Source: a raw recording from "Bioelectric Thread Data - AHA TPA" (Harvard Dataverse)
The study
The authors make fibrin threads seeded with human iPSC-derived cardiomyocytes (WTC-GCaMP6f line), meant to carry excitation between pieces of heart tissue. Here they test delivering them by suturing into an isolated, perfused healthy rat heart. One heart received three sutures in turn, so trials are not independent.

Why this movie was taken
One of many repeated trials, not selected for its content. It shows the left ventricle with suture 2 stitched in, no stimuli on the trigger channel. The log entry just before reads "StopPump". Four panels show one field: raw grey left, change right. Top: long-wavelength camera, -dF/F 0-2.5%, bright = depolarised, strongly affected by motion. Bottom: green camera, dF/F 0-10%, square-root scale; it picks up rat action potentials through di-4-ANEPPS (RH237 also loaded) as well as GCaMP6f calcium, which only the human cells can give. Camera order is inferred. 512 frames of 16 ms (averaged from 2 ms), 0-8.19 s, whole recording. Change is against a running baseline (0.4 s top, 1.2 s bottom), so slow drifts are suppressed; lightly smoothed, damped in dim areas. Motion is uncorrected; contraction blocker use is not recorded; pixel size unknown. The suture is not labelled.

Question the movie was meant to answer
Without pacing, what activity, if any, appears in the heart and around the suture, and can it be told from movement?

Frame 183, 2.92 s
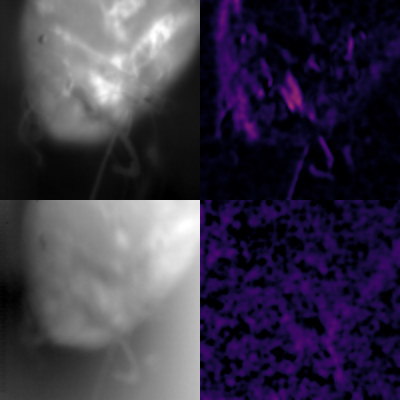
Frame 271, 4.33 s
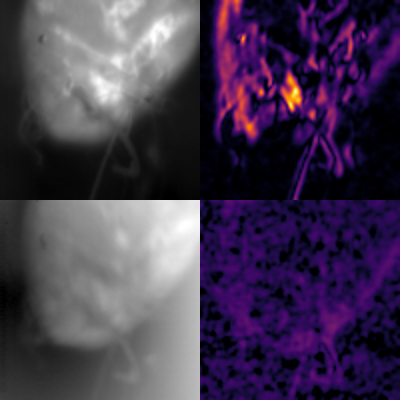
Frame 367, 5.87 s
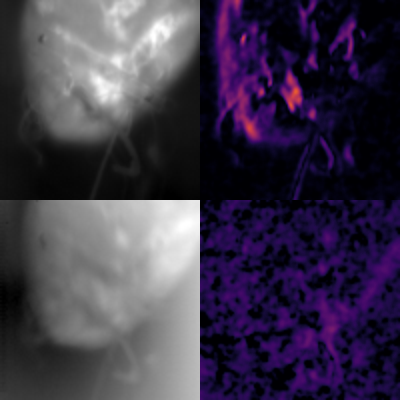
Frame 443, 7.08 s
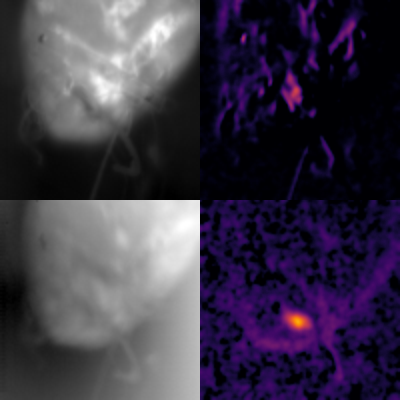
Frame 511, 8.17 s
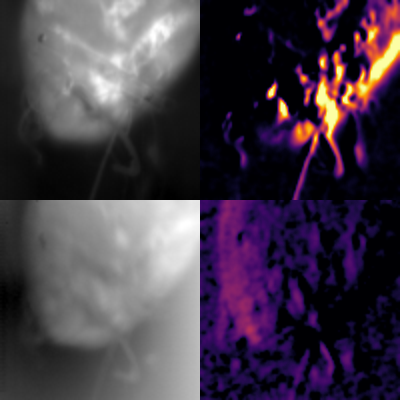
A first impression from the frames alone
A single large, slow green transient at the stitch, probably GCaMP6f calcium in a small group of human cells. Seen: a compact spot, clear at 6.76, 7.00 and 7.08 s, fading at 7.23 s, with a faint remnant at 7.47 s. By the notes it starts near 6.58 s, peaks near 6.82 s at about 18%, and has a half-width near 0.4 s. It persists while the wall moves from the first-flank to the far-flank position, and no long-wavelength flare matches it. The rat upstrokes around it are about 1.5% and half gone within one frame. At 6.30 s, with the wall in a similar far-flank position, the site is dark, so position alone does not make it. Established: only the human cells carry GCaMP6f, and immature human cardiomyocytes have slow calcium transients. Inference: at least one small part of the thread was alive and calcium-competent after being sutured in. Why only one event in 8 s, and why only one spot along the thread, is unexplained. An action-potential-evoked transient and a local calcium wave are not separated here.

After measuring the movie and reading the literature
Stitched-in human heart cells flashed once
In a beating rat heart with a thread of human heart cells sewn into it, one small spot in line with the thread's entry point lit up once for about half a second, most likely a few surviving human cells releasing calcium; they showed no comparable response to the other rat heartbeats recorded.

What cannot be settled comes first. There is no cell-free thread or histology, so human GCaMP calcium is inferred. There is 1 event, at 1 site, in 1 of 2 movies of this suture (about 16.4 s, 45 rat beats), so its trigger is unknown.

What is seen is secure. Near the apex, in line with the strand entry, a compact patch brightens in the green camera from about 6.56 s, peaks near 6.85 s at about 25%, and is nearly gone by 7.5 s. It stands out in the raw panel. The running baseline, averaging to 16 ms and smoothing could not create it: it spans dozens of frames on a fixed baseline. They, with gamma and the 8-bit display, could alter its size and blur its edges.

Movement is at most 0.44 pixel. Rat action potentials at the patch are about 1.2% and continue undisturbed on top of it. The long-wavelength change is about 1% of the green one and of the wrong sign for depolarisation; that small residual is unexplained. The patch contains more than one time course, beyond all 54 nulls, suggesting more than a single point source, though motion of 0.1 pixel and scatter limit this. Delays between its ends are within noise, so I no longer claim demonstrated near-synchrony or electrical connection. A calcium transient in a few living human cells remains the best account (about 85%); an action potential in a connected group is about 55%.

The cells were not seen to follow the rat. My first test of this was insensitive and is withdrawn. A regression that recovers injected responses gives at most 0.5% in this movie and 1.0% in the companion. The latter is nominally positive, but most muscle pixels score as high, so it is not specific. A full-shaped response to every beat is excluded only above about 4-6% of the event. A repeat in the companion movie is excluded above about 1%. A rare response, or one triggered by stretch, remains possible: the foot came about 110 ms after one rat upstroke.

The dataset record says threads shear cells on suturing yet can remain functionally conductive. The nearest paper I opened, PMC12477673, already shows irregular, intermittently entrained human calcium transients acutely after implantation in a perfused heart. Uncoupled GCaMP grafts (PMC4498815), and voltage dyes that miss the graft (PMC7523067), are also known. Left as new is one mapped event beside a sutured cardiomyocyte thread. Cell-free threads, longer recordings and histology would decide it.

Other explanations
- Motion: about 1%. Displacement at most 0.44 px; the same positions recur without signal.
- Debris, bubble or glint: about 4%. Fixed, smooth decay to baseline, red change only about 1% of green. The 0.8 px centroid shift is a small point for it; the red change is a small point too.
- Rat voltage or local ectopic beat: about 2%. The event is about 20x the rat spike and far slower; rat rhythm unchanged.
- Non-myocyte or injured human cell: about 10% (part of the human-cell 85%). The record gives over 80% cardiac purity, so other GCaMP cells are possible; recovery in under 1 s argues against terminal overload.
- Local calcium wave or single-cell release: about 20% (part of the human-cell 85%). Slow travel across the whole spot does not fit a rise seen throughout it within tens of ms, but scatter from a smaller source could mimic this. Pixel size is unknown.
- Other or unidentified: about 8%.
- Trigger (separate question): spontaneous, rare 1:N rat-driven, or stretch. Foot about 110 ms after 1 rat upstroke; not distinguishable.

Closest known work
Nearest: PMC12477673 (opened). Human iPSC-CM mini tissues acutely implanted in Langendorff rabbit hearts; calcium transients, irregular spontaneous firing, intermittent entrainment (delays near 97 ms in one example), 0.34 Hz before implantation. Differs: Cal520, rabbit, hydrogel tissue, light guide. Left as new: a mapped GCaMP event beside a sutured cardiomyocyte thread, 1 event.
PMC4498815 (opened): GCaMP3 grafts in rat hearts; 0 of 6 epicardial patches coupled, about 68 per minute; injected grafts coupled. Differs: 4 weeks after implantation, infarct.
PMC7523067 (opened): uncoupled GCaMP3 grafts in guinea pig; RH237 and di-4-ANEPPS label host, not graft, which could explain the missing red signal. Differs: 2 weeks or more after transplantation.
PMC6004416 (opened): human cardiomyocytes on fibrin microthreads, 0.84-1.03 Hz, in vitro only. These regular rates differ from 1 event in 16.4 s here.
PMC6078349 (opened): paired voltage and calcium in iPSC-CMs; context.
PMC5003011 (title and opening only): fibrin sutures with mesenchymal cells in rat hearts.

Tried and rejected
- Beat-triggered 1:1 limit of 0.1%: withdrawn; injection showed it is insensitive to slow overlapping responses. Replaced by calibrated regression.
- Nominal 1:1 response in 009 (1.04 +/- 0.24%): not specific, as 63% of muscle pixels score at least as high.
- End-to-centre delay as propagation or as proof of synchrony: within the null range.
- Pure one-source event: rejected against 54 nulls.
- Motion: rejected.
- Second event in either movie: none; larger matches elsewhere in 009 coincide with a field-wide step.
- Red counterpart: weak positive residual, unexplained.
- Effect on rat rhythm: none at 16 ms resolution.
- Processing as cause: the event is in the raw panel, with many frames across rise and fall.
- Not done: 2 ms raw data, cell-free threads, histology.

